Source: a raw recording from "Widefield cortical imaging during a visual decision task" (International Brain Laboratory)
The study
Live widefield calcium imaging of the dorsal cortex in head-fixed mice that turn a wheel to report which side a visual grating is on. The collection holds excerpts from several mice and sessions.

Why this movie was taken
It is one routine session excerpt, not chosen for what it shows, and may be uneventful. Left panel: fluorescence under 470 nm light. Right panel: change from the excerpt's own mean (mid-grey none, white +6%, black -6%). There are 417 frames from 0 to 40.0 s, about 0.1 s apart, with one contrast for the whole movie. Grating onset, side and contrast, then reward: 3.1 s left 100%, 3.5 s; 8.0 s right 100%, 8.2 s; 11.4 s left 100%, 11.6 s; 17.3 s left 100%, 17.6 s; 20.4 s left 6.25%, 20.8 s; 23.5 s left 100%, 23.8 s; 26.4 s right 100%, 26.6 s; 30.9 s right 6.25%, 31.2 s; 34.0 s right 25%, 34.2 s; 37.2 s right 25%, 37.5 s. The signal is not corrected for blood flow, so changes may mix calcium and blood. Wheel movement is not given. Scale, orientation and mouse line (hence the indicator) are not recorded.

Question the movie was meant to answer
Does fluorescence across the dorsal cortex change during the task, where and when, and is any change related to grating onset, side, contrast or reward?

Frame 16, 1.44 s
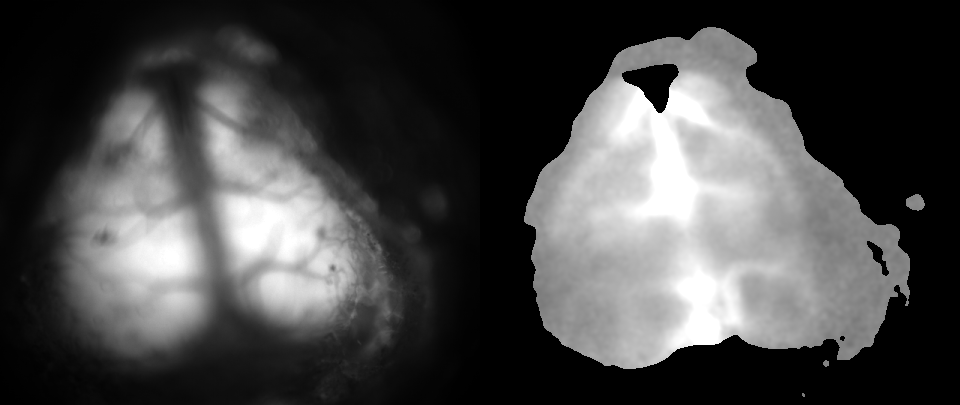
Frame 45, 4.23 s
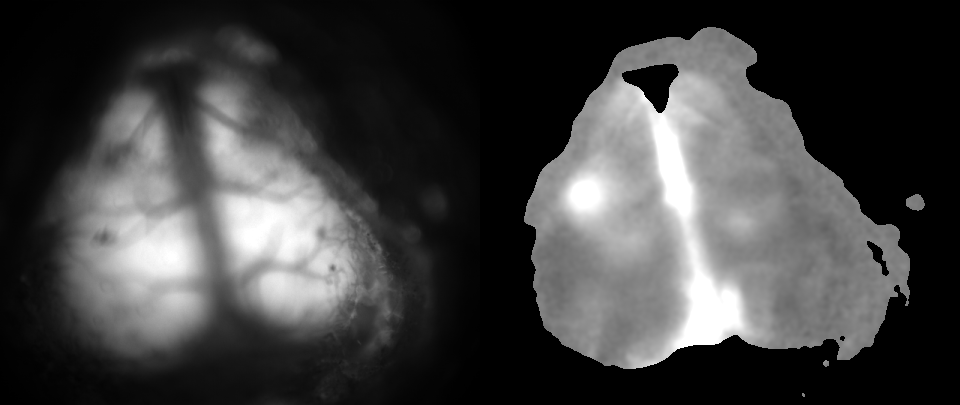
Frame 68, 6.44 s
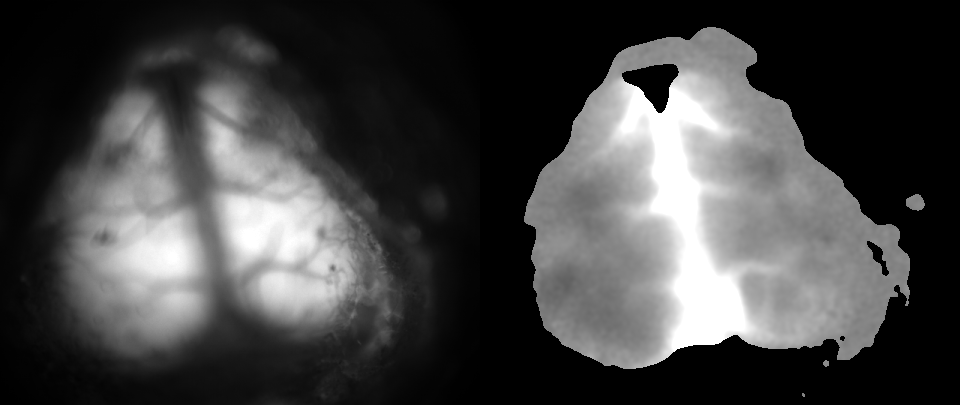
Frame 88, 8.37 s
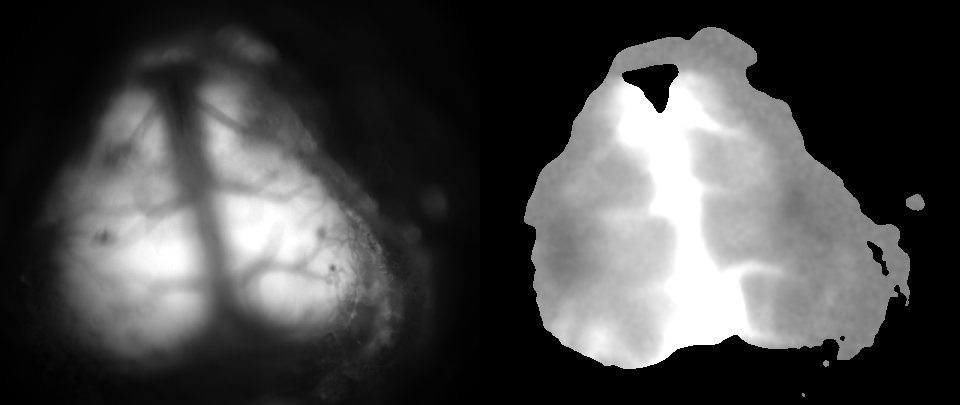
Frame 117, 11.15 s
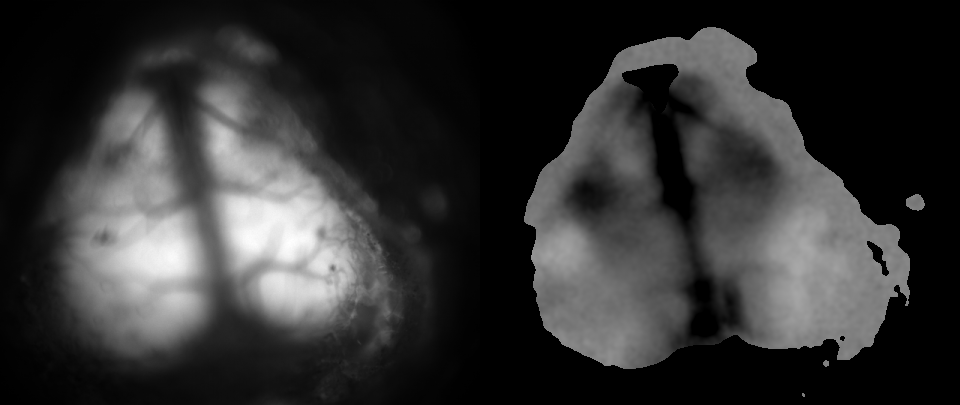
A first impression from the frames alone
Untriggered vessel flips occur only in the long inter-trial intervals, as if they mark movements that postponed the grating. From the trial list, nine onset-to-onset intervals can be measured. Six are short (2.9-3.4 s) and three are long (4.9, 4.5 and 5.9 s). Every abrupt flip from dark to bright outside a trial falls in a long interval (6.44, 29.52 and 15.96 s) or before the first trial (1.35 s); none falls in a short one. The next grating follows each flip by about 1.4-1.75 s. The task is known to restart its quiet period when the wheel moves (PMC8137147), so the flip may be an optical readout of wheel movement. Notes 8 and 15 treated two of these events singly; the match across all intervals was not stated. Long intervals also simply offer more time for a spontaneous movement, so cause and opportunity are not separated.

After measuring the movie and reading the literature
Vein flashes between trials, possibly marking movement
In one mouse the large midline vein brightens suddenly at most choices and sometimes between trials; none of the seven large between-trial flashes that could be timed came in the last second before a grating, but the number is small, most of the evidence comes from this one movie, and it is not shown that the flashes or any movement delayed the grating.

The midline sinus of this mouse jumps from dark to bright within about 0.3 s around choices, in 40 of 42 trials over four sessions. In the main movie it also jumps four times with no grating on screen. Three of these lie between listed trials, all in the three long intervals and none in the six short ones. The first reader's count is right. The steps are in raw fluorescence, so neither subtraction of the excerpt mean nor clipping made them; averaging over the sinus does not make a step, and frames are not repeated. In-plane shift is at most 0.05 px; axial movement was not measured.

Whether flips mark movements that postponed the grating cannot be told. The deciding test needs the wheel trace and reset log, which are missing. The available test did not support delay: extra waiting after a flip, matched for time since feedback, was 0.47 s (7 flips, p=0.12) and 0.06 s outside the main movie. The main-movie flips also start 2.75-4.2 s after reward, when short intervals are ending or over. The 15.8 s flip came when its gap was already long. A 6.2 s gap in another session has no large flip, and outside this movie the split is 2 of 8 against 2 of 23 (p=0.27).

A narrower pattern remains. The task needs 0.4-0.7 s of still wheel before a grating and restarts the timer on movement. None of 7 large flips in FD_21 fell in the last second, against 2.4 expected within session (p=0.03). Without the main movie it is 0 of 4, with under one to one expected (p=0.19-0.38). The last half second is quieter than matched times (p<0.001, and p=0.0002 without the main movie), but the one-second window is null without the main movie (p=0.39), level tests there are null, and cortex shows the same half-second quietness, so the vessel is not special. A uniform redraw gave p=0.07.

In FD_14 and FD_36, 10 of 16 flips fell within a second of a grating, as many as chance gives, though the detector catches only 14 of 21 trials there.

Movement is the likeliest cause: six measured error trials show the step without water, and published work finds fast blood loss from midline veins at locomotion onset (PMC11931294). Movement, wheel turning and blood emptying are inferred, not seen. What may be new is only the timing of these steps against gratings, in one mouse.

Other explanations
1) Opportunity only: long gaps hold more spontaneous movements. For: flips are late (2.75-4.2 s after reward), a 6.2 s gap has none, extra wait not significant. Against: 0 of 7 in the last second (p=0.005-0.03), but that rests largely on 3 main-movie flips. About 55% for the 3/3 versus 0/6 split; can coexist with gating.
2) Impatient turn at the expected grating time: 2 of 3 flips start at 2.75 and 2.83 s after reward, when short intervals end. Needs the wheel trace. About 30%.
3) Movement without wheel turning (posture, grooming, licking): would not reset the timer. Not excluded. In FD_14 and FD_36 rises do not avoid the grating, and a check found larger rises before gratings than in matched controls; weak detection there (14 of 21 trials) limits this. About 30%.
4) Slow recovery after each trial: the dark-start rule prevents early flips. Part of the short-interval absence; about 30%.
5) Display or image shift: right-panel clipping is avoided; shift at most 0.05 px in plane; axial movement not measured. About 5% for the step itself.

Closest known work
Nearest: PMC11931294 (opened in passages). Locomotion evokes a fast early fall in total haemoglobin in large veins draining to the sagittal sinus and in meningeal veins. Same: quick loss of absorption in midline veins, there at measured movement. Differs: treadmill, haemoglobin spectroscopy, no decision task or trial timing.
PMC4181491 (opened): 29 dural vessels constricted in locomotion, 8 did not respond, 3 dilated; pial vessels dilated. Same direction; single-vessel two-photon.
PMC12119086 (opened in passages): GFP brightens about 1% at locomotion onset; the authors suspect the sinus adds occlusion in ACC. Same artefact class; no inter-trial timing.
PMC8137147 and PMC13200138, passages: wheel movement resets the 0.4-0.7 s quiet timer. This is the gating rule; no vein signal in the passages.
PMC8324299, passages: wheel task with widefield imaging, a still period and widespread movement activity; no vessel readout in the passages.
Left as new: only the timing of untriggered sinus steps relative to gratings, in one mouse.

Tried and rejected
Right-panel values rejected (clipped). First registration attempt failed, replaced by a linear shift estimate with a control. An early fixed-window test had one FD_21 flip, no power. Uniform redraw within each flip's interval: p=0.07; pooled at-risk null: p=0.004; matched for time since feedback: p=0.005 pooled, 0.03 within session. Map similarity: untriggered flips 0.92, 0.97, 0.75, 0.97 in the main movie and 0.55-0.93 elsewhere, but the 95th percentile of random times is 0.93 in two sessions, so not decisive. A minimum-lag test chosen from the data was dropped as optimistic. Not corrected for the number of thresholds and windows tried. FD_24, FD_28 and the second FD_36 movie were not opened; no wheel trace.

